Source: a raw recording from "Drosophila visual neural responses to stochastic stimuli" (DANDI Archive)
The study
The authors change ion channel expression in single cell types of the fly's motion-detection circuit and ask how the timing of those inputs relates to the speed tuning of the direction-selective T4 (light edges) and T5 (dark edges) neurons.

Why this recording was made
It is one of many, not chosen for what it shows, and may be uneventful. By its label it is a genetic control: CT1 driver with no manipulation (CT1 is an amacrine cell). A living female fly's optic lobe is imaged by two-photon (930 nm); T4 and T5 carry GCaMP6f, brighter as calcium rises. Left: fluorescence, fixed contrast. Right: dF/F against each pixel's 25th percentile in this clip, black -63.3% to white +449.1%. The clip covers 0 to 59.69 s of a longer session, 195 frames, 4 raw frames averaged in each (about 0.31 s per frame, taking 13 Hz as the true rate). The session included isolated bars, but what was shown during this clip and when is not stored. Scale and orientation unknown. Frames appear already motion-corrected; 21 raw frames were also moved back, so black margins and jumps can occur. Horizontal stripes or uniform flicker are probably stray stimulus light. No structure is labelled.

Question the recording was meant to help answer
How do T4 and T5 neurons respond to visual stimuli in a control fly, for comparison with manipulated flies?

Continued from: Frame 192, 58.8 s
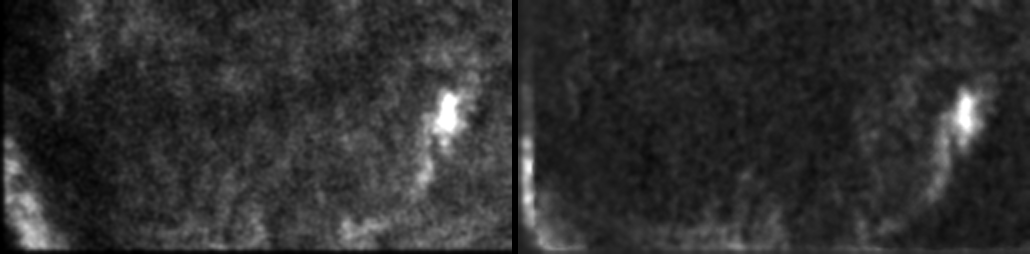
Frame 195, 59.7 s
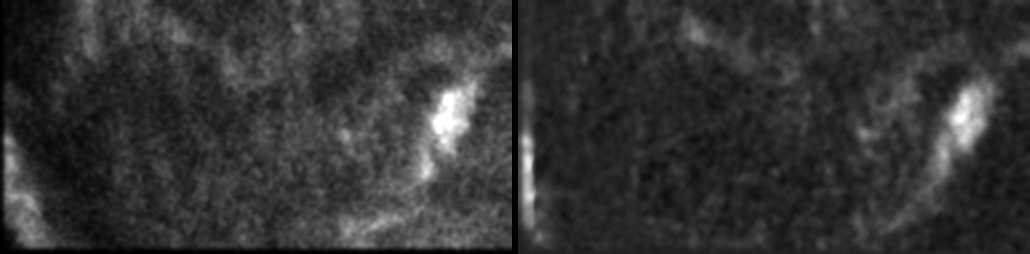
The T4/T5 neurites far from the dim zone hold their response in place while it recruits nearby branches. By 59.1 s raised calcium fills more of the beaded cluster, and the curved trail reaches nearer the margin. To the end of the clip the cluster keeps its extent and loses only about a tenth of its signal, so drive probably continues, or calcium is only beginning to be cleared.

A faint ring of branches on the dim-zone side shows from 59.1 s, but no moving front appears. This matches the same cluster's first response, which held for about three seconds and preceded the first wave by about two; the clip ends about a second and a half after onset, too early to tell whether a wave follows here. The cluster differs from the wave sites, where each group gave way to the next within about half a second. A slow or stationary stimulus could explain the difference, but the stimulus is unknown.

A patch on the far side of the mesh rises from 59.1 s and strengthens to the end. It was not raised with the cluster the first time, so it may be a second driven group, though focus may contribute. The marginal strip and the clump's dF/F fade, supporting brain movement as part of their earlier rise.

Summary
T4 and T5 neurons compare neighbouring visual inputs that differ in timing, which makes them selective for the direction of light and dark edges, respectively. From other work, the GABAergic cell CT1 contacts both sets of dendrites, T5 more heavily than T4 [PMC6338461]. Here GCaMP6f shows a population mostly near resting calcium, interrupted by brief, local drive.

After a weak opening response and a quiet start, one beaded cluster is driven from 9.2 s and held for about three seconds. Waves then recruit successive neurite groups away from the dim zone at 11.4-14.5 s and 24.3-26.5 s. Two more run toward it at 34.2-36.6 s and 46.5-48.9 s. In the waves most sites stay above half their peak for about 0.6 s, as expected if an edge crosses a retinotopic map. Other responses stay in place for longer, around 18-21, 22-26 and 36-45 s. Quiet spells at about 31.5-34 and 52-58 s precede, respectively, the third wave and the return of the first cluster at 58.2 s. Brain movement distorts some fine processes and amplitudes.

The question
This movie answers the question partly. Control T4/T5 neurites respond strongly and locally from a low baseline, and neighbouring groups follow one another in order. The clearest evidence is at 12.0-13.8, 24.6-26.2, 34.5-36.0 and 46.8-48.0 s. Calcium usually falls within about half a second once the front passes, although some sites hold it for seconds (59.7 s). Three other control flies show responses at nearly the same times, near 8-9, 12, 24-25, 33-35, 46-47 and 57-58 s, so the events are very probably evoked by a shared stimulus schedule rather than spontaneous.

The stimulus direction, speed and contrast are unknown, so direction selectivity and speed tuning cannot be measured, and T4 cannot be told from T5. With no manipulated fly, the clip offers only a qualitative reference and says nothing about CT1's role.

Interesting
1. Two waves run one way, then two the other, about 12 s apart within each pair and 10 s between pairs. Waves in the same direction share a strip of neurites (strongly in the first pair, partly in the second), while opposite waves barely overlap. This would fit differently tuned subtypes in separate lobula plate layers. I am confident of the directions and the separation in this fly, less so of the layers; the separation is less clean in the other controls. Test: align many trials to the stimulus log and map each site's direction preference and receptive field.

2. The cluster driven from 9.2 s responds again, in the same pattern, about 49 s later, and holds its calcium for seconds while wave sites keep theirs for about 0.6 s. A repeating stimulus probably drives it slowly or while stationary. The match and the difference in duration are firm, the cause is not. Test: present identical edges and static bars at several positions, speeds and directions, labelling T4 or T5 alone, and image dendrites and terminals separately.

3. The clump across the dim zone responds strongly in the first wave of each pair and stays near baseline in the second, whatever the direction. A similarly placed clump in another control fly does the same, which makes focus an unlikely explanation. The two waves of a pair may be edges of opposite contrast, and the clump may hold parts of only T4 or only T5; that is a guess. Test: present light and dark edges separately, with a calcium-insensitive marker to correct for movement.

